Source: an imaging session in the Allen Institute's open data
# Inhibition in visual cortex switches state in a mouse that barely does its task

Ten minutes into an hour of flashed pictures, the inhibitory network in this mouse's primary visual cortex changed its way of working. About one inhibitory neuron in six climbed to a high level of activity and stayed there, with short breaks, for fifty minutes. The pictures kept their usual schedule throughout. The mouse was meant to report changes of picture, but did so above chance only for a few minutes just before the switch.

One might expect the visual cortex of such an animal to be dull. Instead, in the high state, its deep inhibitory cells became less synchronised, the population told the pictures apart almost perfectly, and the upper cells responded more strongly when a picture was left out. The response to a change of picture stayed about the same size. Through both states, the cells kept a fixed order within each flash, including a sharp exchange between two small groups just after the picture disappeared.

## The cells and the experiment

Cortical inhibitory neurons fall into a few families. In the textbook account, parvalbumin (PV) cells respond quickly and restrain the cell bodies of excitatory neurons. Somatostatin (SST) cells are recruited more gradually and inhibit dendrites. VIP cells, common in the upper layers, mainly inhibit SST cells and are inhibited by them in return. Layer 1 has further types of its own.

Here all these families were targeted with the fast calcium indicator jGCaMP8s, in a seven-month-old female mouse. The recording covers 866 cell bodies in eight planes, from 45 to 335 µm deep, each 400 µm across and sampled 9.5 times a second. Activity is given as ΔF/F, the percentage change in a cell's fluorescence. No marker distinguishes the families, so every family name attached to a group below is a guess.

The head-fixed mouse stood on a disc and watched one of eight natural images flash for 250 ms every 750 ms. The image repeated until it changed, which happened 336 times, and the task was to lick at a change. On 198 occasions a flash was omitted. Five minutes of grey screen came before and after the task, and a film ended the session. This was a late stage of the training series, using the second image set, so the pictures were probably no longer new.

The mouse licked in time for only 10 changes. It answered none of 35 in the first six minutes, 7 of 23 in the next four, and 3 of 278 afterwards, no better than the 1 to 2% rate at which it began licking to unchanged images. Whether water was on offer is not recorded. Running speed and pupil size are also unavailable, so the states below are defined by the neurons themselves.

## A sixth of the cells hold a plateau for most of an hour

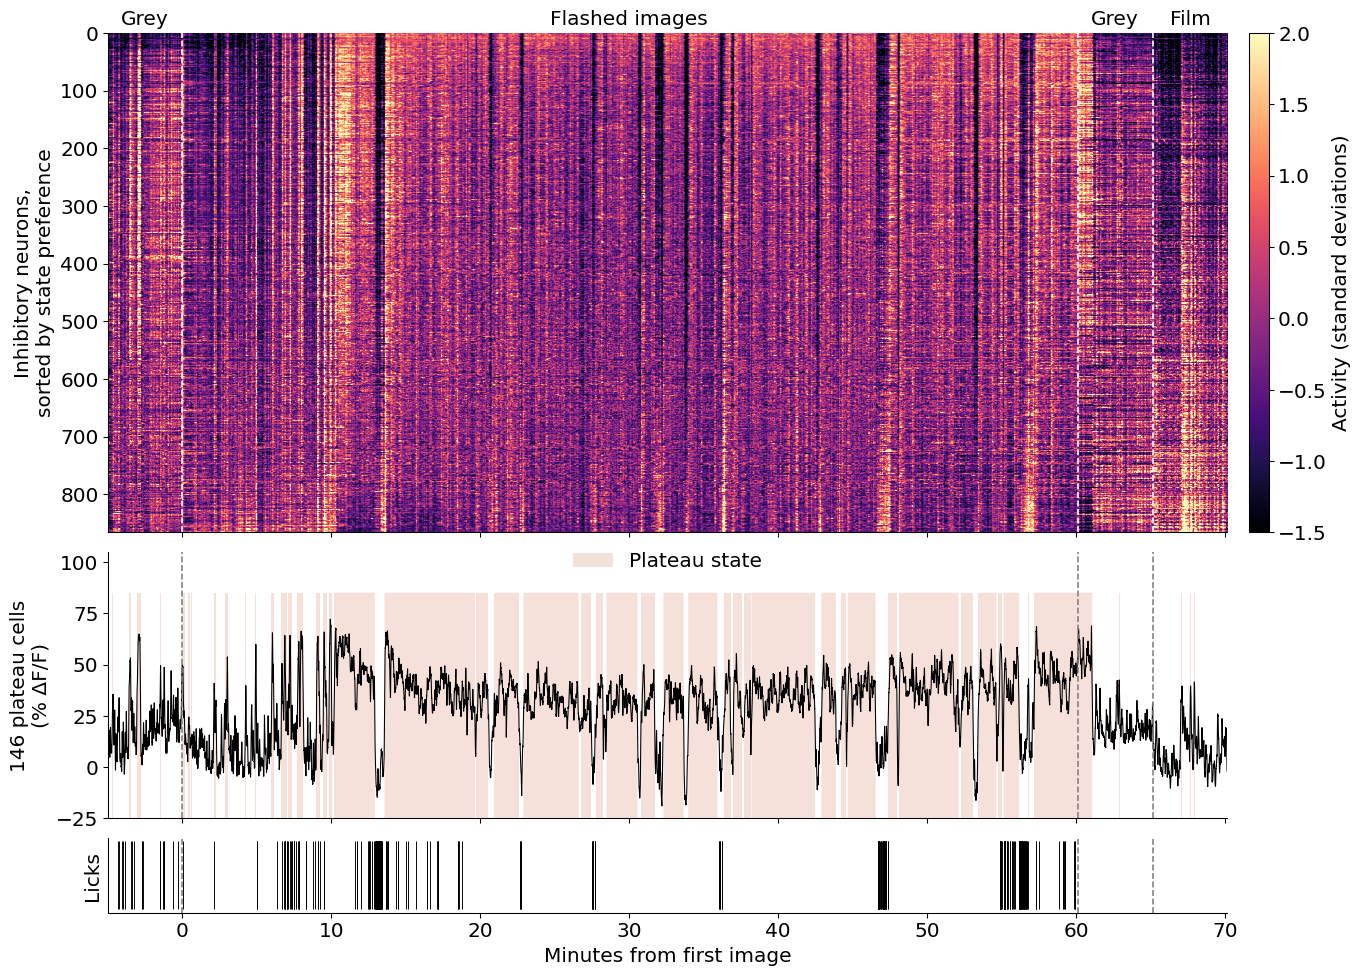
The figure shows every cell across the session, with the most state-dependent cells averaged beneath. In the first ten minutes of the task, the network spent about a quarter of its time in a high state, in bouts of at most 25 seconds. Over the next fifty minutes it spent 85% of its time there. This plateau was broken about 25 times by returns to a low state, typically lasting 10 to 20 seconds.

In all, 146 cells (17%) were more active on the plateau by over one standard deviation, compared with both the early low state and the later breaks. Their median rise was 28% ΔF/F. Only two cells fell by the same standard. These plateau cells were the top of a continuum, since 85% of all cells rose at least slightly. They made up a third of the population at 259 µm, but just 1% at 45 µm and 5% at 335 µm. The breaks resembled the opening minutes: a cell's preference measured against one predicted its preference against the other (correlation 0.79). The switch was therefore reversible, which bleaching or slow drift would not be.

Movement of the tissue is an unlikely cause. A shift in focus should dim about as many cells as it brightens, and the planes ended the session within 1 µm of where they began. The neuropil, the mesh of fibres around each cell, brightened only a sixth as much as the plateau cells did.

The plateau also loosened the coupling between deep cells. In the low state, they rose and fell together in waves lasting a few seconds. Their average pairwise correlation was 0.34 early on and 0.26 in the breaks, and it dropped to 0.09 on the plateau. A threefold drop survived complete removal of neuropil light, whereas a smaller one among shallow cells largely vanished.

The best guess is that the mouse began to run. Locomotion raises activity in VIP, SST and PV cells during visual stimulation (Pakan and colleagues, 2016), and inhibitory subtypes differ systematically in their preference for running or synchronised rest (Bugeon and colleagues, 2022). Mice in this task typically stop running to lick (Garrett and colleagues, 2020). In keeping with that, licks after the switch came at 23 per minute in the breaks and 2 per minute on the plateau, although the few earlier licks favoured the high state. Licking does not explain the breaks, since 19 of the 25 contained none. Nor did the plateau need the pictures. It outlasted the last one by 58 seconds.

## Shallow cells prefer the gaps and deep cells prefer the pictures

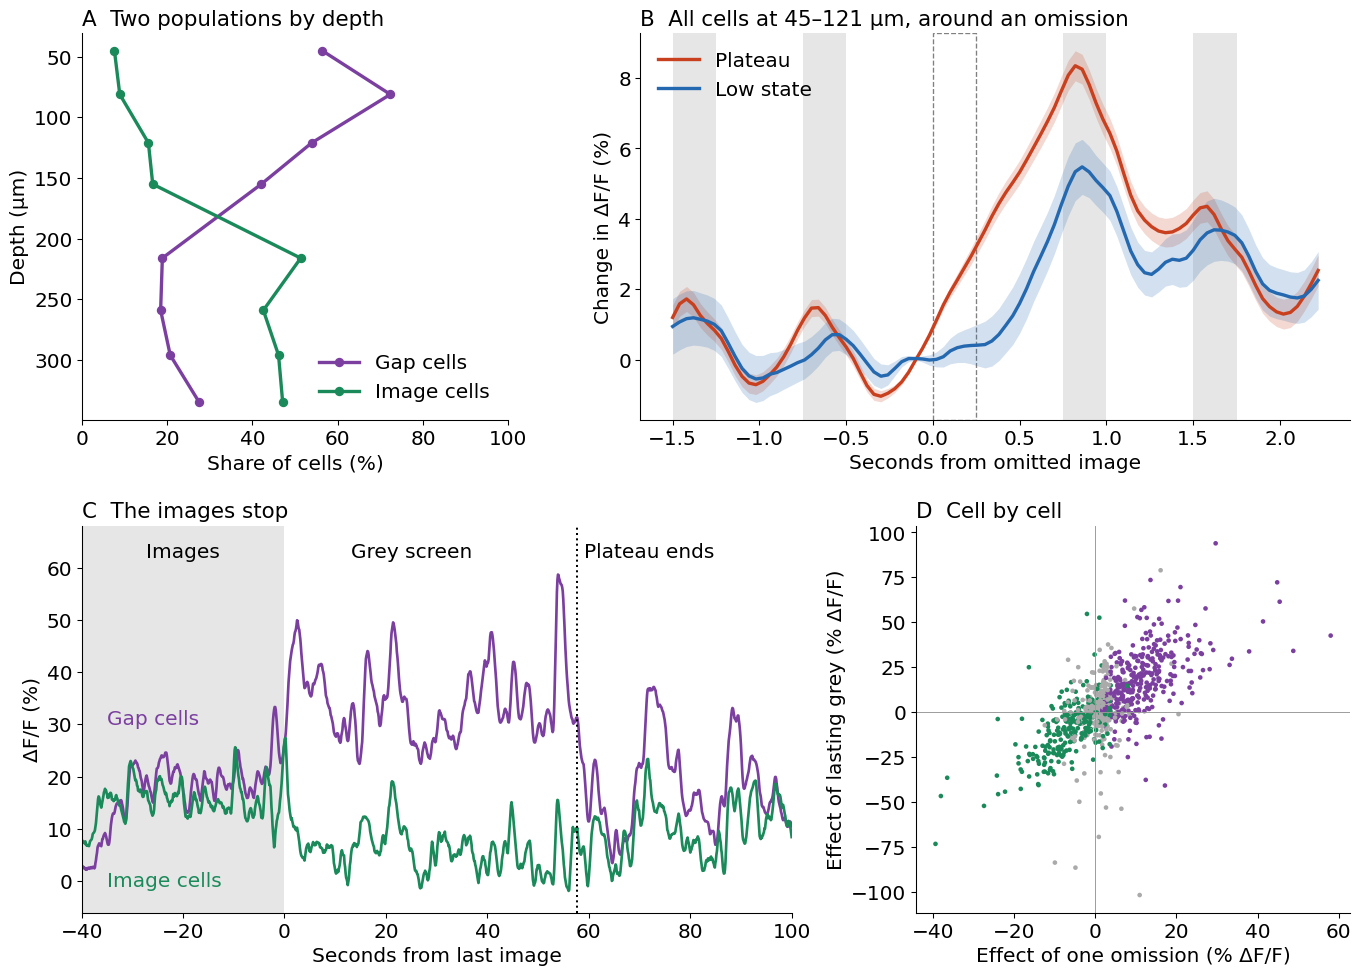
Omissions reveal what each cell does when a picture fails to arrive. In 258 cells (30%), activity was higher with the flash than without it. Call these image cells. Another 335 (39%) climbed during the lengthened blank. Call these gap cells. Ordinary flashes treated as mock omissions picked out almost no cells.

The two populations trade places with depth (panel A). Between 45 and 121 µm, 62% of cells were gap cells and 11% were image cells. From 216 µm down, the shares were 21% and 47%. Gap cells were densest at 81 µm, where they made up 72% of the recorded cells. The reversal survived a stricter removal of neuropil light. The steepest step coincides with a change of imaging channel, so its exact sharpness deserves caution.

The gap cells behave as identified VIP cells do with familiar images, which suppress them and leave them to ramp up between flashes (Garrett and colleagues, 2020). Their abundance near the surface suggests that layer 1 types join in. The depth gradient probably reflects where the families live, with PV and SST cells taking over further down. If so, each flash shifts inhibition towards the deeper cells, and each blank hands it back to the upper ones.

## The omission response looks like release, and depends on state

A response to a missing picture is tempting to read as surprise. On the plateau, its timing argues otherwise. Shallow gap cells began climbing about 0.2 seconds after the previous picture ended. They were rising at 14% ΔF/F per second just before the next was due, and at 13 to 16% per second after it failed to appear. The moment of omission left no mark. The climb simply continued until a picture cut it off. Nitzan and Buzsáki (2025) found similarly unbroken ramps in spike recordings from this task.

The end of the task supplied one very long omission (panel C). Gap cells doubled their activity, from 16 to 34% ΔF/F, and held it for the following fifty seconds, long after any particular flash could have been expected. Image cells fell from 16 to 6%. Across all cells, the effect of one missing flash predicted the effect of lasting grey (rank correlation 0.71, panel D). When the plateau ended, gap cells dropped back to 16%, although the screen was the same grey.

The brief ramp also depended on state (panel B, where grey bars are flashes and the dashed box is the omitted one). Taking all 316 cells at 45 to 121 µm, activity rose by 6.1% ΔF/F late in the blank on the plateau, over 137 omissions. It rose by 2.4% in the low state, over 46. The difference remained when starting levels were matched. It was clear for the opening minutes (2.1%) and uncertain for the later breaks (3 to 4%), which held only about 20 omissions.

In the opening minutes the ramp was delayed as well as smaller, gathering pace only about a third of a second after the picture was due. The later breaks showed no clear delay. Ramping was thus weakened but still present, which agrees with Garrett and colleagues' finding that VIP cells ramp even in stationary mice.

A simple mechanism would cover most of this. Gap cells receive a steady drive that depends on state, and each picture holds them down through inhibition from image cells. The stronger the drive, the faster they climb when the picture goes. The known mutual antagonism of VIP and SST cells, which prefer low and high contrast respectively (Millman and colleagues, 2020), would suit that role. This remains an interpretation. The pictures that drove image cells hardest did not hold gap cells lowest, and the delayed rise in the opening minutes leaves room for a true expectation signal.

## A picture recruits fast inhibition, then slow inhibition

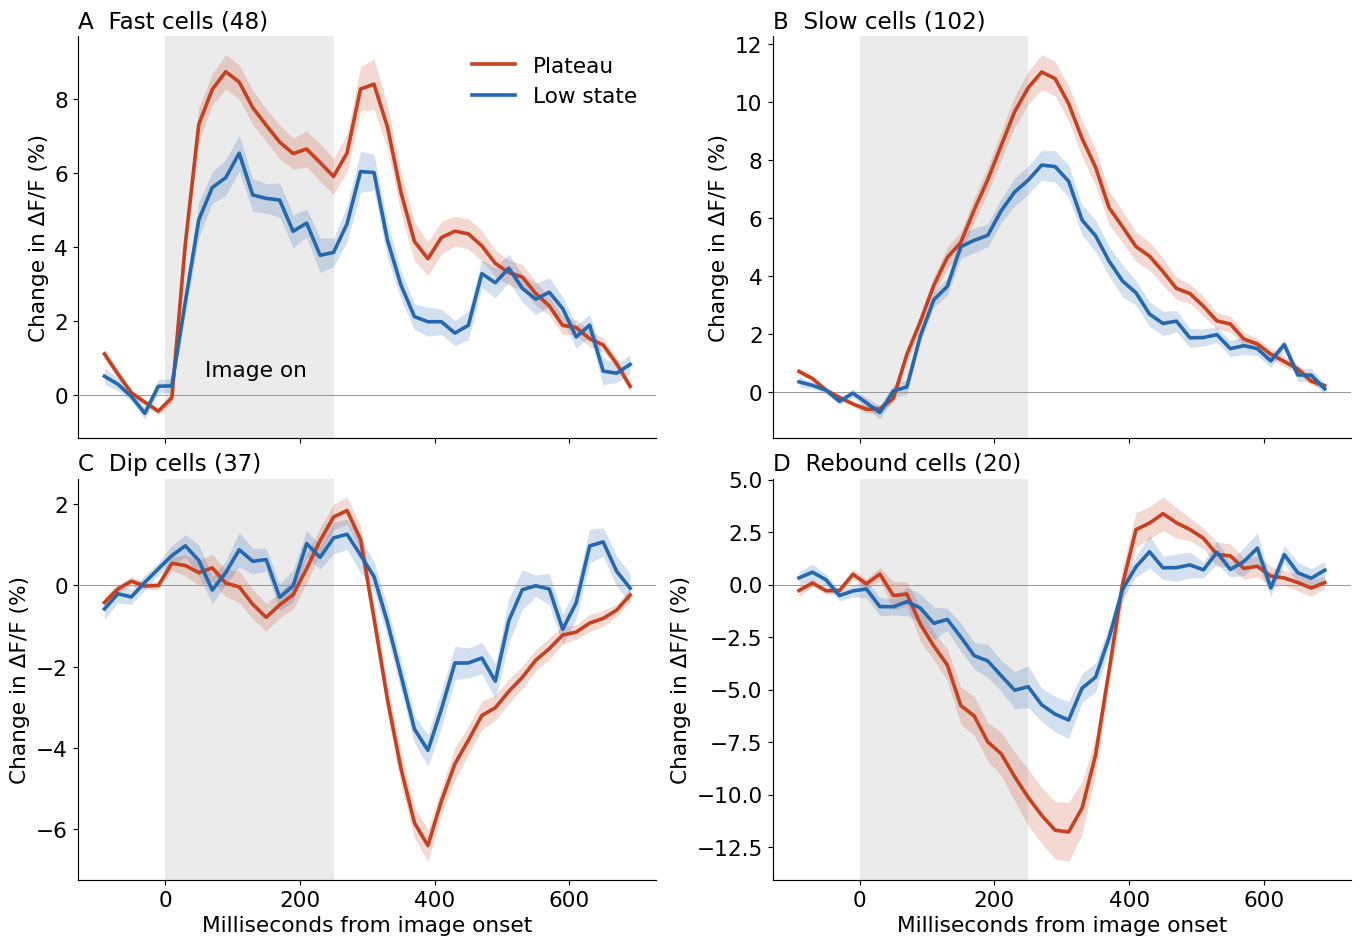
Because the flashes fell at different moments of the microscope's scan, thousands of repeats resolve timing much more finely than a single frame. Among 234 image cells with a repeatable time course, the time to reach half the peak response ranged continuously from about 35 to 195 ms (10th to 90th percentile). Each cell kept its place in this order across separate halves of the flashes (correlation 0.87).

At one end were 48 fast cells (panel A). They reached half their peak at about 35 ms, peaked near 90 ms, and sagged while the picture was still on. Then 44 of them rose again, peaking about 50 ms after it vanished. They mark both edges of the stimulus. Of the 48, 42 lay at 216 µm or deeper, and these had large cell bodies, with a median cross-section of 126 µm² against 99 µm² for deep cells overall.

At the other end were 102 slow cells (panel B). They started about 40 ms later, reached half their peak at about 150 ms, and kept climbing until the picture ended. They had no second peak. Both groups were broadly tuned, with a typical cell giving at least half its best response to five of the eight images. The groups were identified on the plateau, yet the same shapes reappeared in the low state at about three quarters of the size.

The fast cells fit PV basket cells, which receive strong excitation that weakens with use. The slow cells fit SST cells, whose excitatory inputs strengthen during sustained firing. Slower calcium handling could exaggerate the slow cells' climb, but it less easily explains their later start. Screen and scan timing may make all these times up to 30 ms too early, which does not affect the order.

## The end of a picture sets off an exchange between two small groups

The least expected responses came after the picture had gone. Thirty-seven dip cells (panel C) changed little during a flash, on average, and then dropped abruptly by about 8% ΔF/F. They reached bottom 140 ms after the picture ended and recovered over the next 300 ms. They lay at 259 µm or deeper, where they formed 11% of the population, and similar cells were rare higher up. They too had large cell bodies, with a median of 122 µm².

Twenty rebound cells (panel D), mostly deep as well, did nearly the reverse. The picture pushed them steadily down by 12% ΔF/F, almost mirroring the rise of the slow cells. From about 60 ms after it ended they shot upward, gaining 15 points by 200 ms. Their steepest rise came as the dip cells reached their lowest point.

Both patterns followed all eight images, recurred at about 60% of the size in the low state, and were essentially absent when the flash was omitted. The neuropil dipped at the same moment, but the cells' dip survived its complete subtraction, and the rebound was present with no subtraction at all. About half of each group were plateau cells (18 of 37 and 9 of 20). Cells that look alike over minutes can therefore move in opposite directions over a tenth of a second.

The sequence suggests a mechanism, though it proves no connection. The fast cells' burst at the end of the picture comes first, and may briefly silence the local excitation that keeps dip cells active. Meanwhile the slow cells shut off and may release the rebound cells, which could deepen the dip by inhibiting the dip cells directly. Whatever the wiring, the first 200 ms of each blank contain their own ordered pattern of inhibition.

## Both states signal changes, and the plateau sharpens picture identity

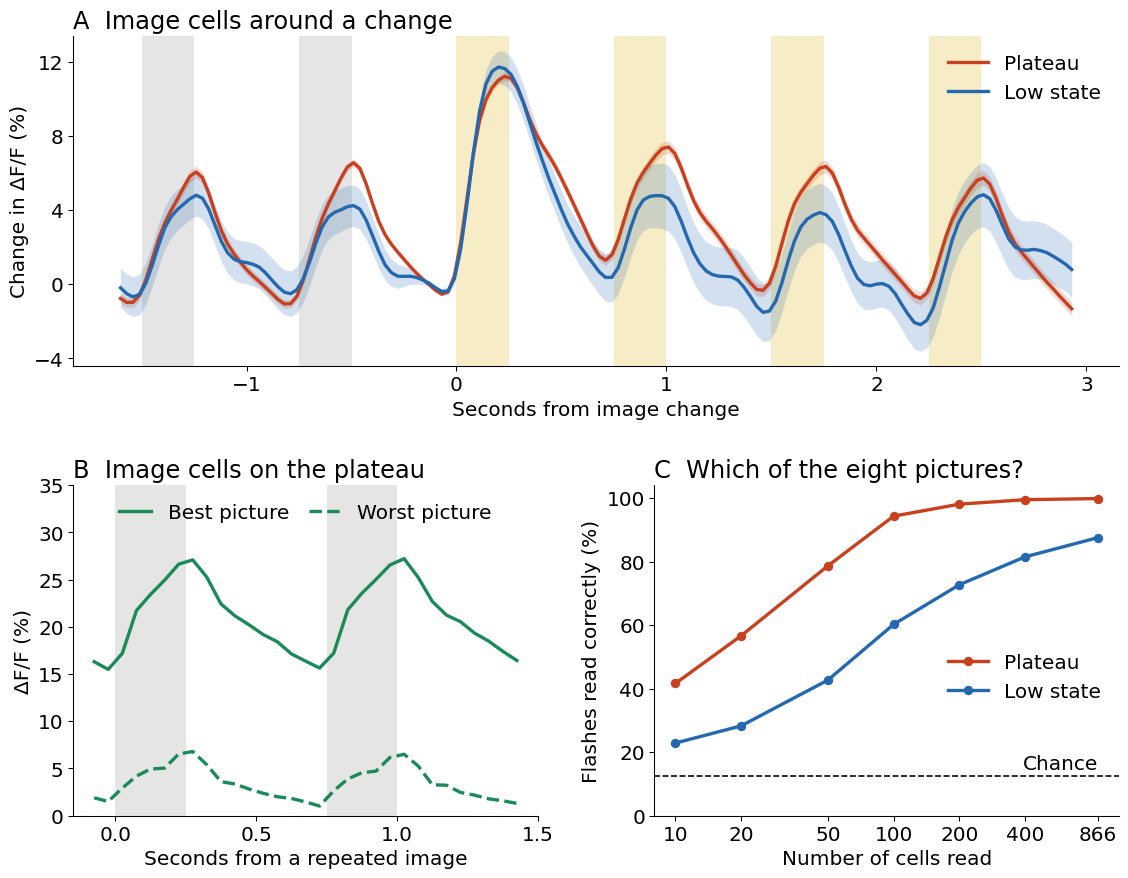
Although the mouse hardly reported changes, its inhibitory cells registered them. Over the 316 changes with no lick nearby, 344 cells (40%) responded more to the new image than to the preceding repeat, or about a quarter with neuropil light fully removed. Almost none responded less. A linear readout, tested on flashes it had not seen, told a change from a repeat 88% of the time on the plateau and 85% in the low state.

Image cells gave a similar response to a change in both states, about 10% ΔF/F (panel A, where yellow bars are the new image), though the low-state value blends 11% in the opening minutes with 9% in the breaks. The response to a well-repeated image was 5.6% on the plateau and 4.0% in the low state. A change therefore stood out by a factor of 1.8 on the plateau and 2.6 in the low state, a difference owed mostly to the opening minutes.

Adaptation was quick and did not accumulate. The added response had gone by the second showing, and peak activity was close to its usual level by the third, 1.5 seconds after the change. Across successive thirds of the fifty-minute plateau, changes evoked 10.3, 10.2 and 10.3%, and repeats evoked 5.7, 5.4 and 5.6%.

Each repeated picture also set its own lasting pattern of activity. On the plateau, image cells sat 19% ΔF/F higher during their best picture than their worst, and still 16% higher late in the blank (panel B). Slowly decaying calcium may account for much of this persistence. A readout of activity levels named the picture on over 99% of plateau flashes and 88% of low-state flashes (98% in the opening minutes, 73% in the breaks), with equal numbers to learn from. The plateau's advantage was clearest in small groups: 50 random cells gave 79% against 43% (panel C). Identity reached the upper layers too. On the plateau, the shallow cells alone gave 95%, against over 99% for those at 259 µm and below.

The change response probably arises because a new image arrives through excitatory pathways that the old one has not adapted. Such input may be strong enough to drive inhibitory cells well in either state. The weaker, adapted input would benefit more from an aroused, desynchronised cortex. A steadier gaze or wider pupil on the plateau could also improve the identity signal, and cannot be excluded.

## What this session suggests

In this one mouse, poor task performance went with an active and precise visual cortex. The mouse missed most changes in both states, so the switch does not explain its failure. Changes were signalled in the inhibitory population all hour, so visual cortex is unlikely to have missed them. The depth arrangement and the order of cells within a flash probably reflect cell type and wiring. Internal state appears to set how strongly the upper cells fill the blanks and how few cells suffice to identify a picture. Molecular identification of the dip and rebound cells would show whether they are distinct subtypes, or familiar ones with unfamiliar timing.

